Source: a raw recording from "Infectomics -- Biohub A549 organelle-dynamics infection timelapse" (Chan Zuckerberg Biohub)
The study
A collection of live timelapses of A549 human lung adenocarcinoma cells, made to follow organelles during flavivirus infection. With this marker, 9 fields of uninfected control (well A2) and 45 fields of dengue virus at MOI 5 (five other wells) were filmed on a combined label-free and light-sheet microscope.

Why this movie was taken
It is one of the uninfected control fields (no virus or vehicle added); nobody chose it for what it shows. Left panel: light-sheet fluorescence, green = SEC61B (endoplasmic reticulum), magenta = pAL40 (viral infection reporter). From general knowledge, not the record, such sensors are anchored in the ER and move into the nucleus once cut by the viral protease. Right panel: label-free phase of the same field, one plane. 67 frames, 30 min apart, from 3 to 36 h after the other wells were infected (taking the archive's time as the first frame); 0.227 µm per pixel. Fluorescence is a projection that may not span the whole cell depth, shown with fixed contrast and gamma 0.7; bright parts can saturate. Bleaching, drift and focus are uncorrected. Fields of one well may overlap.

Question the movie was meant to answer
Without virus, how do the cells, the ER marker and the reporter's level and location behave over this period, as a baseline for the infected wells?

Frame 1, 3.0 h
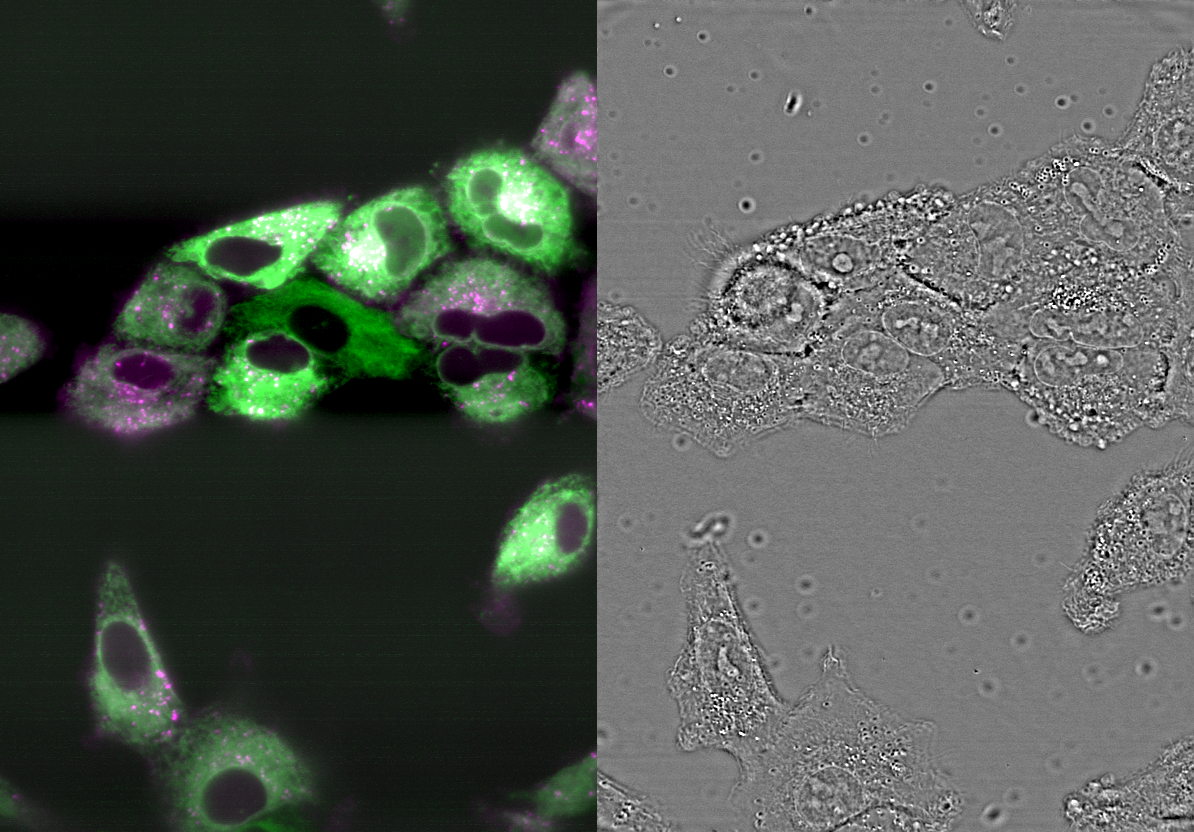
These A549 cells are lung epithelial-derived cancer cells, growing here as a cohesive island with a few spread neighbours outside it. SEC61B belongs to the translocon, the channel that feeds new proteins into the ER, so it marks a membrane system continuous from the nuclear envelope to the cell edge. Dengue replicates on ER membranes, and its protease should release pAL40 from the ER so that it enters the nucleus. With no virus, this field tests how the ER and reporter behave on their own.

At 3 h the ER looks intact: SEC61B outlines the nuclei and fills the cytoplasm, densest beside them. Its level varies greatly between neighbours, probably from uneven expression. pAL40 is mainly cytoplasmic and strongly punctate, clustering beside indented nuclei in two cells; the puncta could be lysosomes, Golgi-region vesicles or aggregates. One SEC61B-positive cell has almost no reporter anywhere, whereas reporter-positive nuclei carry pAL40 at about 0.3–0.45 of the nearby cytoplasm. In most of them SEC61B is below 0.2, so cytoplasm above or below the nucleus explains only part of this; a little free reporter is possible. It sets the background for judging cleavage.

Several cells have lobed or paired nuclei, so irregular nuclear shape exists without infection. One cell at the island's edge is rounded and fringed by fine, probably retraction, fibres; the outlined nucleus seen there probably belongs to a flat cell beneath it, so it may be in or near division.

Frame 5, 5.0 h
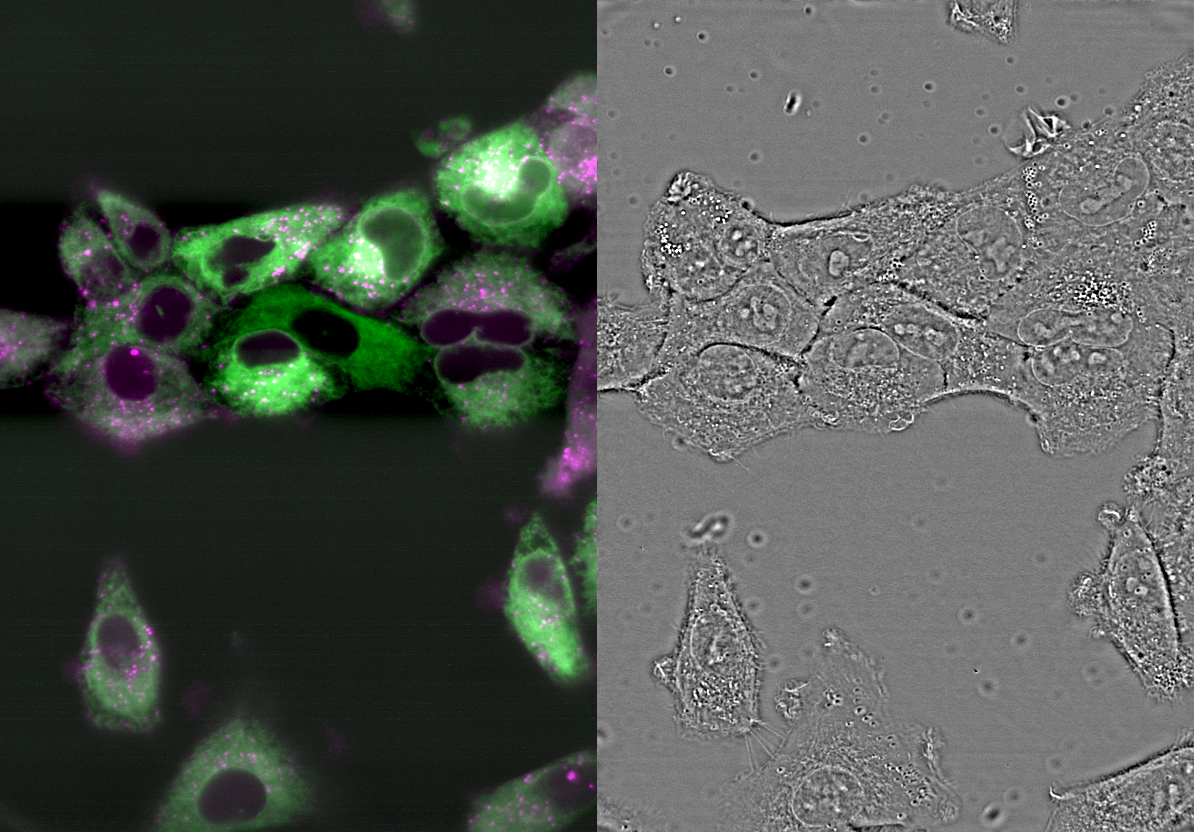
The rounded cell at the island's edge has divided. It blebs vigorously at 3.5 h, two small nuclei are visible by 4.0 h, and by 5.0 h two small, reporter-dim daughters are spreading, both containing ER and pAL40 puncta. The flat cell beneath remains in place with its own nucleus. The earlier fringe therefore fits retraction fibres of a mitotic cell.

pAL40 stays cytoplasmic and punctate, with no sustained nuclear rise, even in the daughters, whose nuclear envelopes must have just re-formed. The reporter-poor cell keeps its black nucleus.

The lobes in the upper cell join into one crescent-shaped nucleus around its bright juxtanuclear region, so it is not binucleate. SEC61B in one island-edge cell dims as its bright, crowded margin flattens, probably because it thins rather than loses ER. Isolated cells keep remodelling: two below draw apart, leaving fine retraction fibres.

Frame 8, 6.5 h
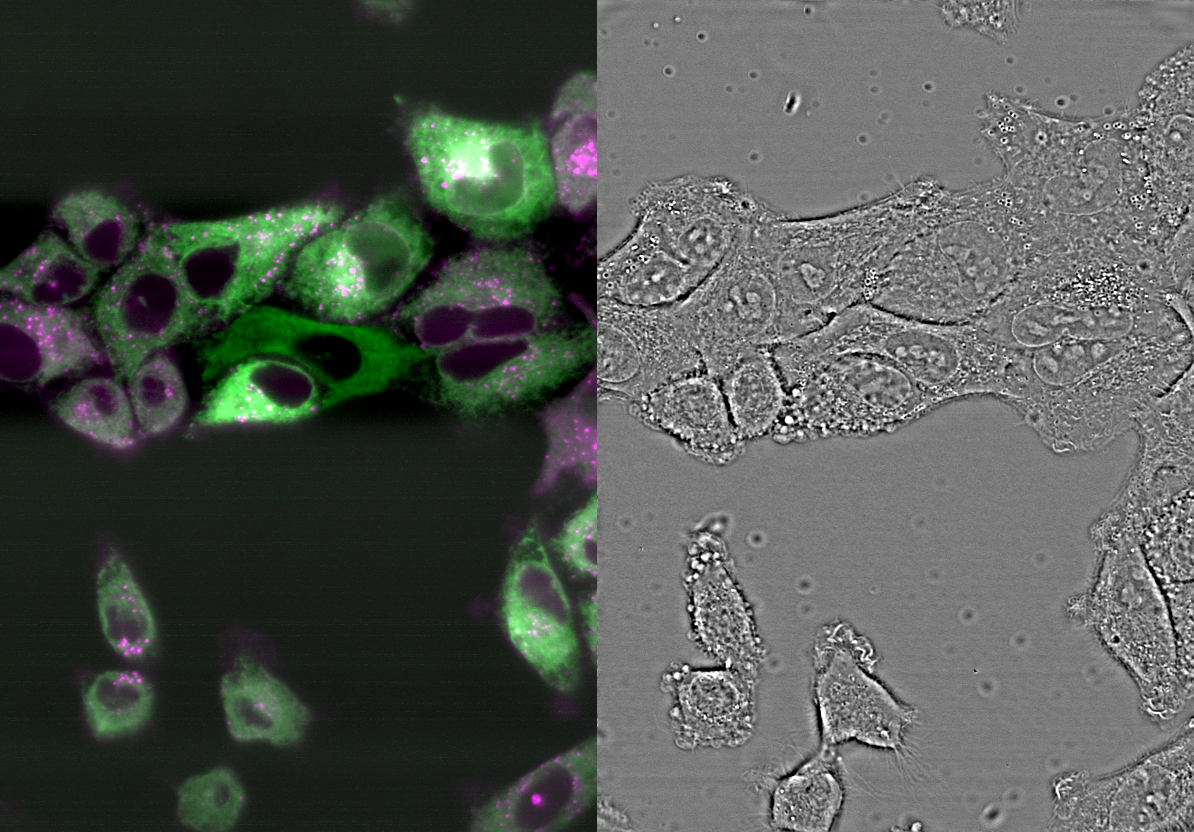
Three cells complete division in this interval: the flat island-edge cell and both isolated cells below. All round up by 6.0 h and are paired daughters by 6.5 h, an abrupt change at this sampling. The lower isolated cell is a teardrop on retraction fibres at 6.0 h and two smaller cells joined by a narrow bridge at 6.5 h. The rounded cells keep SEC61B around a dim, irregular centre, as expected when mitotic ER is excluded from the spindle and chromosomes. The daughters then regain small, ER-bordered nuclei.

pAL40 puncta pass to daughters and cluster where the upper isolated pair meets. The new nuclei show reporter haze. In the isolated daughters SEC61B over the nucleus is high too, about half the cytoplasmic level or more, so much of the haze is probably cytoplasm above or below in these thick cells, though brief mixing at mitosis is possible. Interphase nuclei show no sustained rise.

The bright cell beside the reporter-poor one contracts and blebs as its neighbour rounds, but its nucleus stays outlined. Its SEC61B brightens while compact, supporting thickness as a signal driver.

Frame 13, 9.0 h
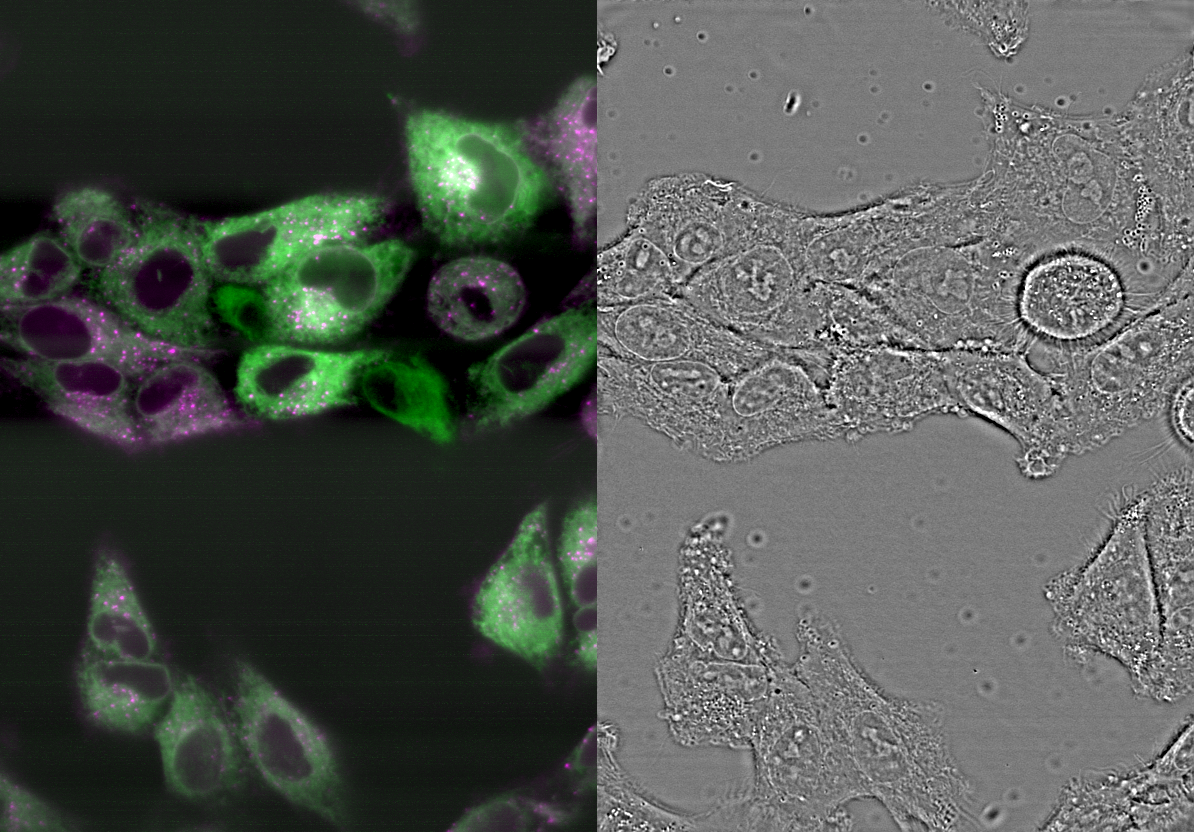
Proliferation continues: the reporter-poor cell divides, a cell at the field's lower corner becomes a round pair by 8.0 h, and the cell with the bilobed nucleus enters mitosis. The reporter-poor cell loses its nuclear outline by 8.0 h, is paired and round at 8.5 h, and by 9.0 h its daughters lie on either side of the brighter neighbour, both still reporter-poor. Low reporter is thus inherited here, probably reflecting low expression. The bilobed-nucleus cell rounds between 8.5 and 9.0 h, with SEC61B and pAL40 puncta surrounding a dark, irregular centre, so that nuclear shape did not prevent mitotic entry.

Earlier daughters flatten and their nuclei enlarge and darken. This favours overlying cytoplasm as the source of the earlier haze, although exclusion of briefly mixed reporter remains possible. The lower isolated pair retains a thin, SEC61B-positive bridge at 7.0 h, supporting division, then spreads; the upper pair flattens together and its clustered puncta disperse. Interphase pAL40 remains cytoplasmic.

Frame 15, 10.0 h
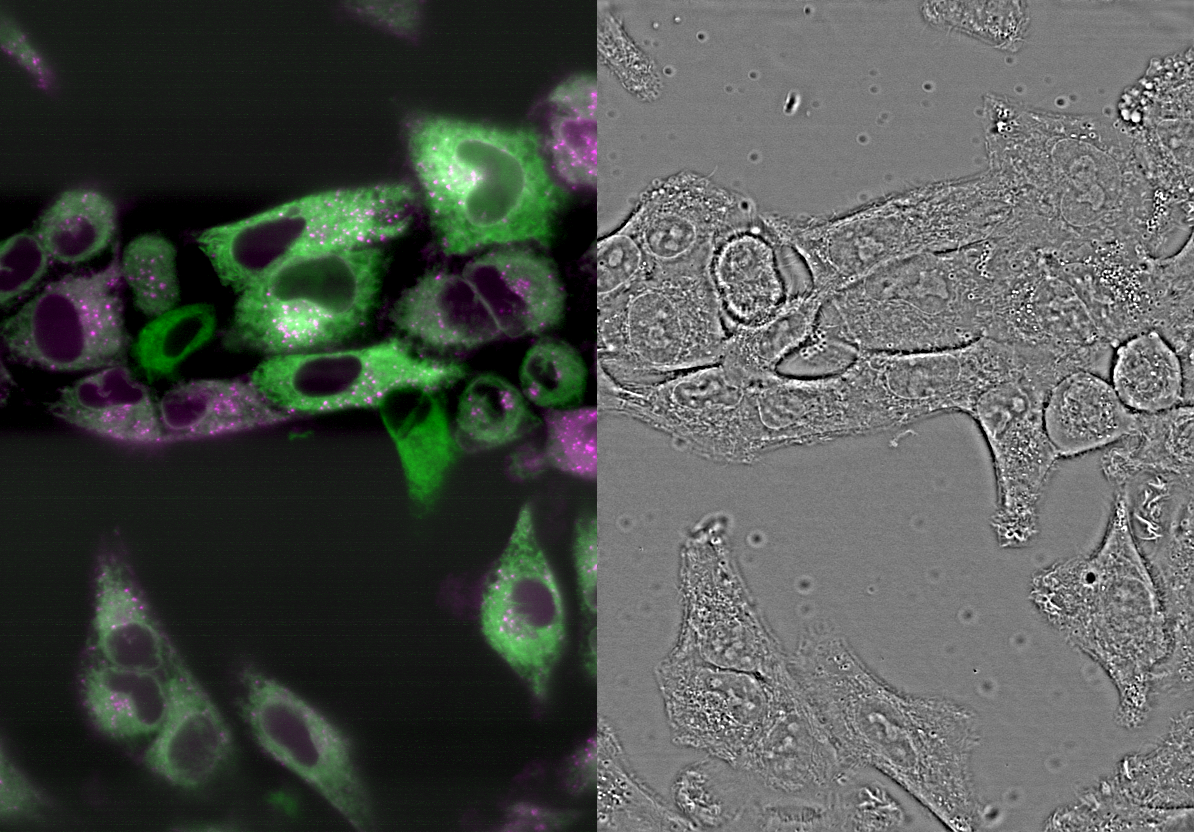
Two further divisions finish in this interval, and a third cell has entered mitosis. The formerly bilobed-nucleus cell has split by 9.5 h, with blebs or vesicles around its daughters. By 10.0 h they have flattened side by side, their dark nuclei separated by a thin SEC61B-positive line, probably adjoining nuclear and cortical ER. The flat cell below shows an outlined nucleus at 9.0 h, patchy ER exclusion while rounding at 9.5 h, and two round daughters at 10.0 h, so rounding and division fit within an hour. To the left, another cell rounds and loses its nuclear outline; I cannot see that it has divided. A reporter-rich cell cut by the right edge is round at 9.0–9.5 h and spread again by 10.0 h, probably also dividing partly out of view.

pAL40 puncta go to both daughters and cluster beside their new nuclei, without lasting nuclear entry. In two bright flat interphase cells the nuclear haze includes SEC61B, a membrane protein that should not be free in nucleoplasm. Their SEC61B haze is as strong as or stronger than the reporter's, relative to cytoplasm, while other flat bright cells lack it, so overlying cytoplasm is not a sufficient explanation; free tag or inner-membrane SEC61B is possible. The reporter-poor daughters stay reporter-poor; one elongates into open space, probably migrating.

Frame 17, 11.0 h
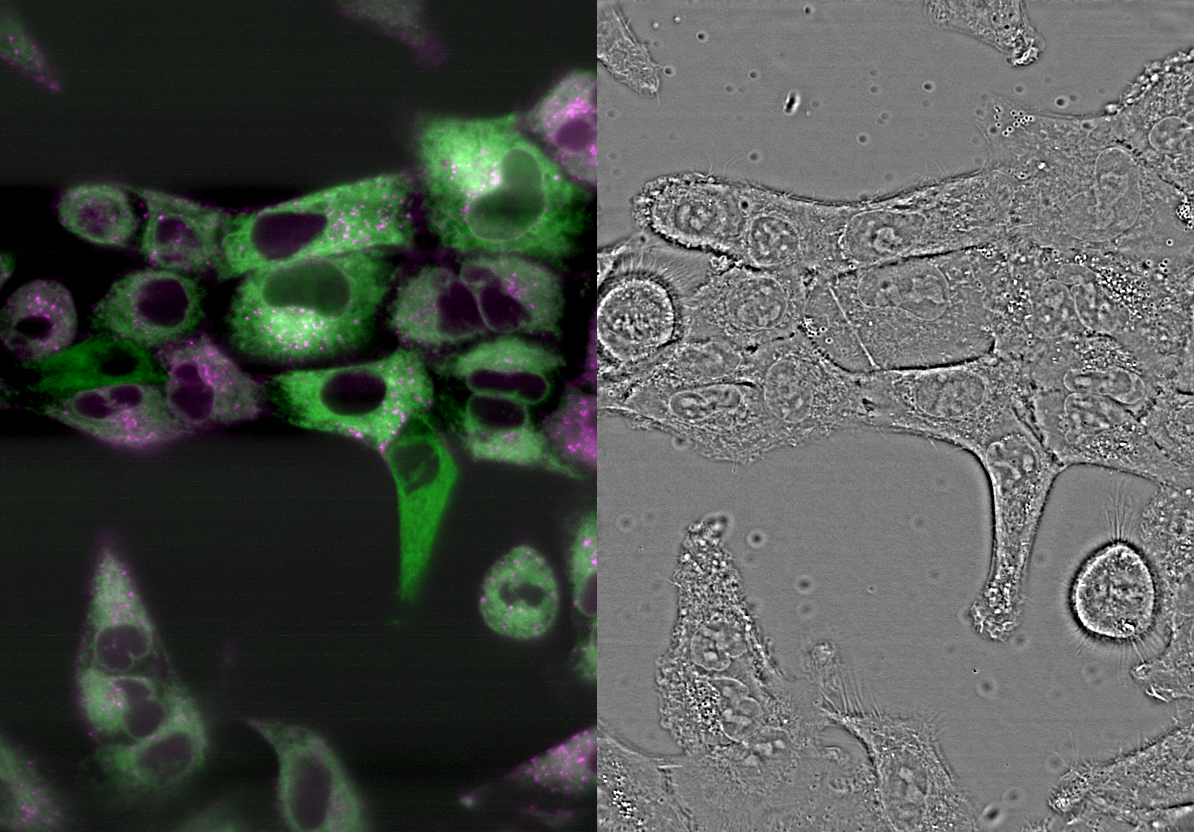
The uninfected cells keep cycling. The rounded cell on the left that I could not confirm dividing has become two small cells with re-outlined nuclei by 10.5 h, and these spread with larger nuclei by 11.0 h. Two more cells enter mitosis: the large flat neighbour at the island's left end and the isolated cell to the lower right. Both still have outlined nuclei at 10.5 h, but by 11.0 h they are round and fringed by retraction fibres, with ER around an irregular dark centre, probably the chromosomes and spindle.

The round daughters at the island's right side flatten within half an hour, and their nuclei are elongated and parallel by 11.0 h. One daughter of the formerly bilobed-nucleus cell now shows a small extra ER-bordered compartment, either a nuclear lobe or a micronucleus.

pAL40 remains punctate and cytoplasmic, with dark nuclei after division. The reporter-poor daughter stretches farther into open space; a SEC61B-positive line across its nucleus is probably an envelope fold.

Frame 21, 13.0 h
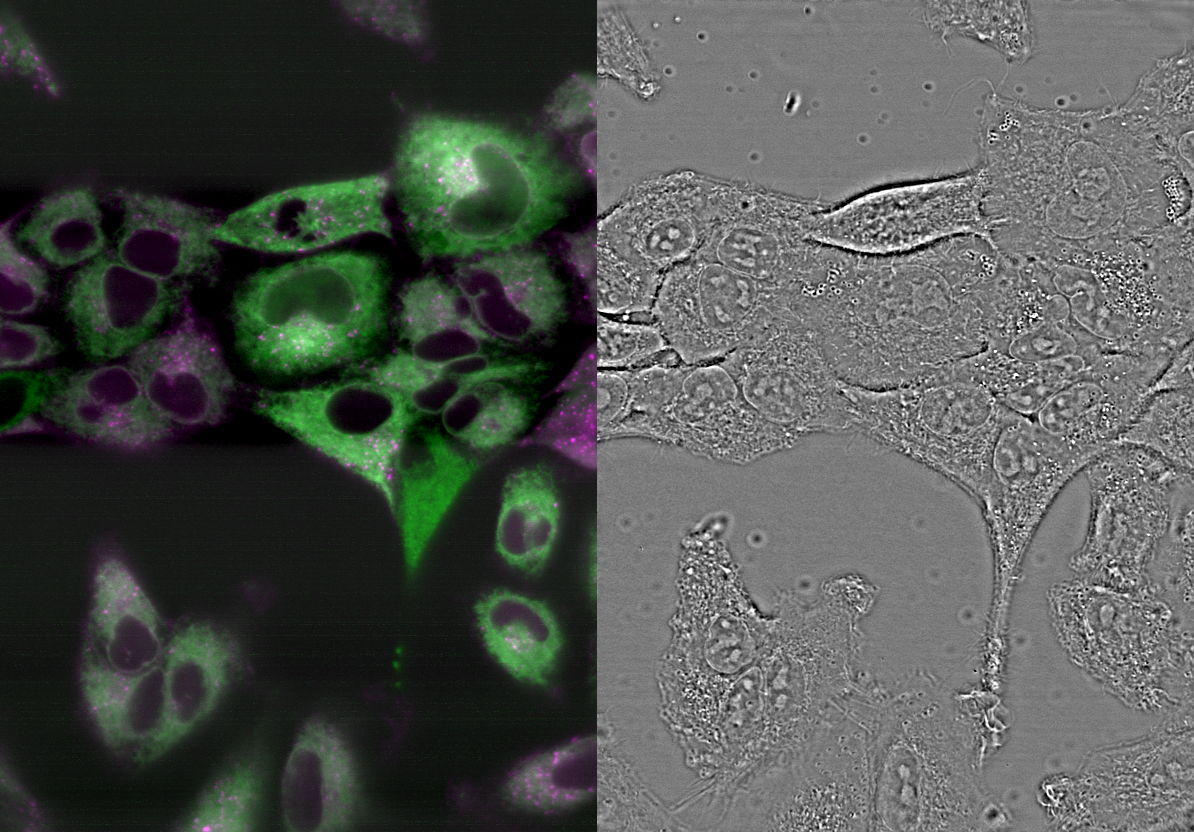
The uninfected culture keeps cycling, and interphase nuclei reshape within hours. The cells that rounded at the left end and lower right have both divided by 11.5 h. By 13.0 h the lower-right daughters are flat, with bright ER and pAL40 puncta beside their notched nuclei. The upper island cell now enters mitosis: its nucleus is still visible at 12.5 h, but by 13.0 h it contracts into a thick spindle shape, and SEC61B projects into an irregular dark centre, suggesting envelope breakdown.

One daughter at the island's right side has its elongated nucleus bend, narrow and appear as two compartments by 13.0 h, probably lobes squeezed by crowding. The small compartment I noted beside its neighbour above now looks continuous with the nucleus, favouring a lobe over a micronucleus.

The reporter-poor daughter's nucleus barely advances while its process lengthens and thins, so I cannot call this migration. pAL40 shows no sustained nuclear rise.

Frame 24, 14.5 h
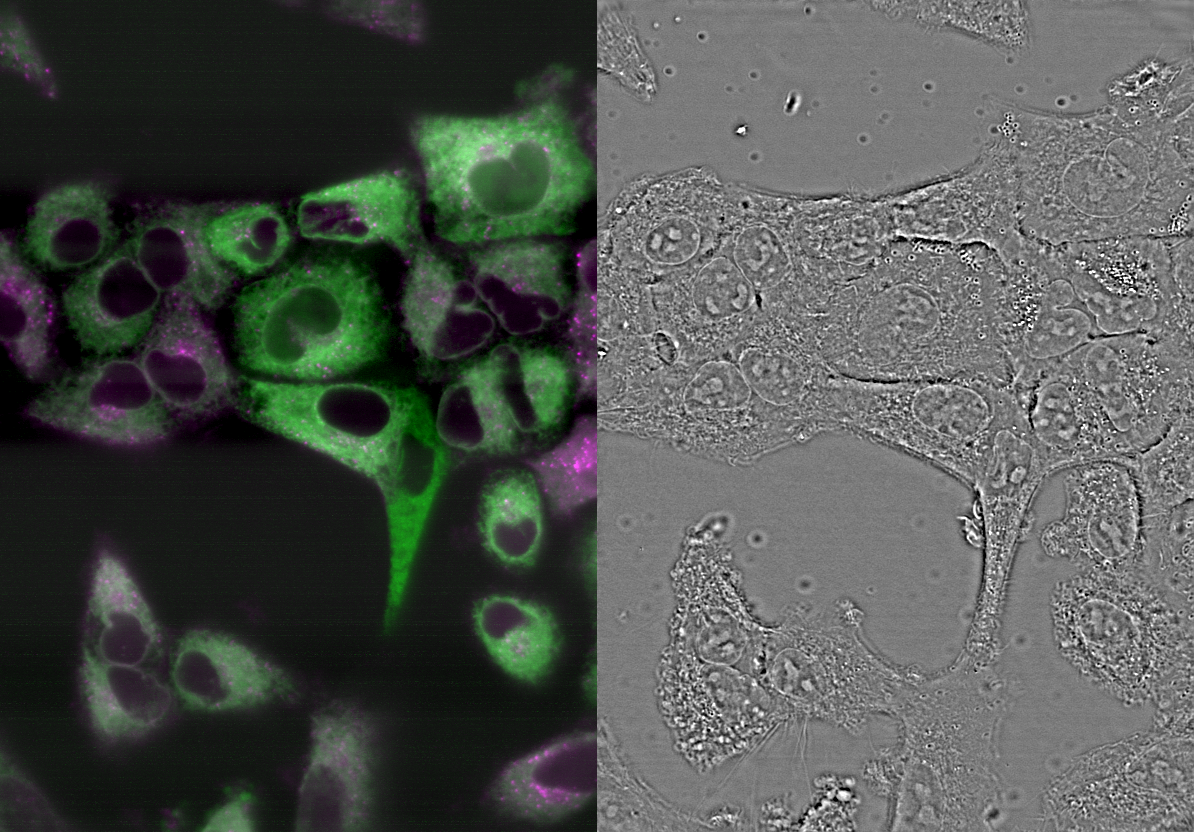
The upper spindle-shaped cell completes division, confirming that it was mitotic. By 13.5 h it is two round cells joined by a narrow bridge; they spread, one blebbing at 14.0 h, and by 14.5 h have folded, ER-bordered nuclei. Both inherit pAL40 puncta, and reporter-bright strands crossing one new nucleus at 14.0 h are probably cytoplasm in folds or above it.

The two compartments on the island's right side were lobes of one nucleus: they join as an hourglass at 13.5 h, arch at 14.0 h and straighten into a rod by 14.5 h. This fits a deformable nucleus squeezed as its cell shifts around a neighbour. The cell above again shows a small round compartment beside its nucleus, so lobe or micronucleus remains open.

The reporter-poor daughter's long process retracts from its tip while its nucleus barely advances, arguing against sustained migration. At the lower edge, a cell contracts and blebs; mitosis or death are both possible. Interphase pAL40 stays cytoplasmic.

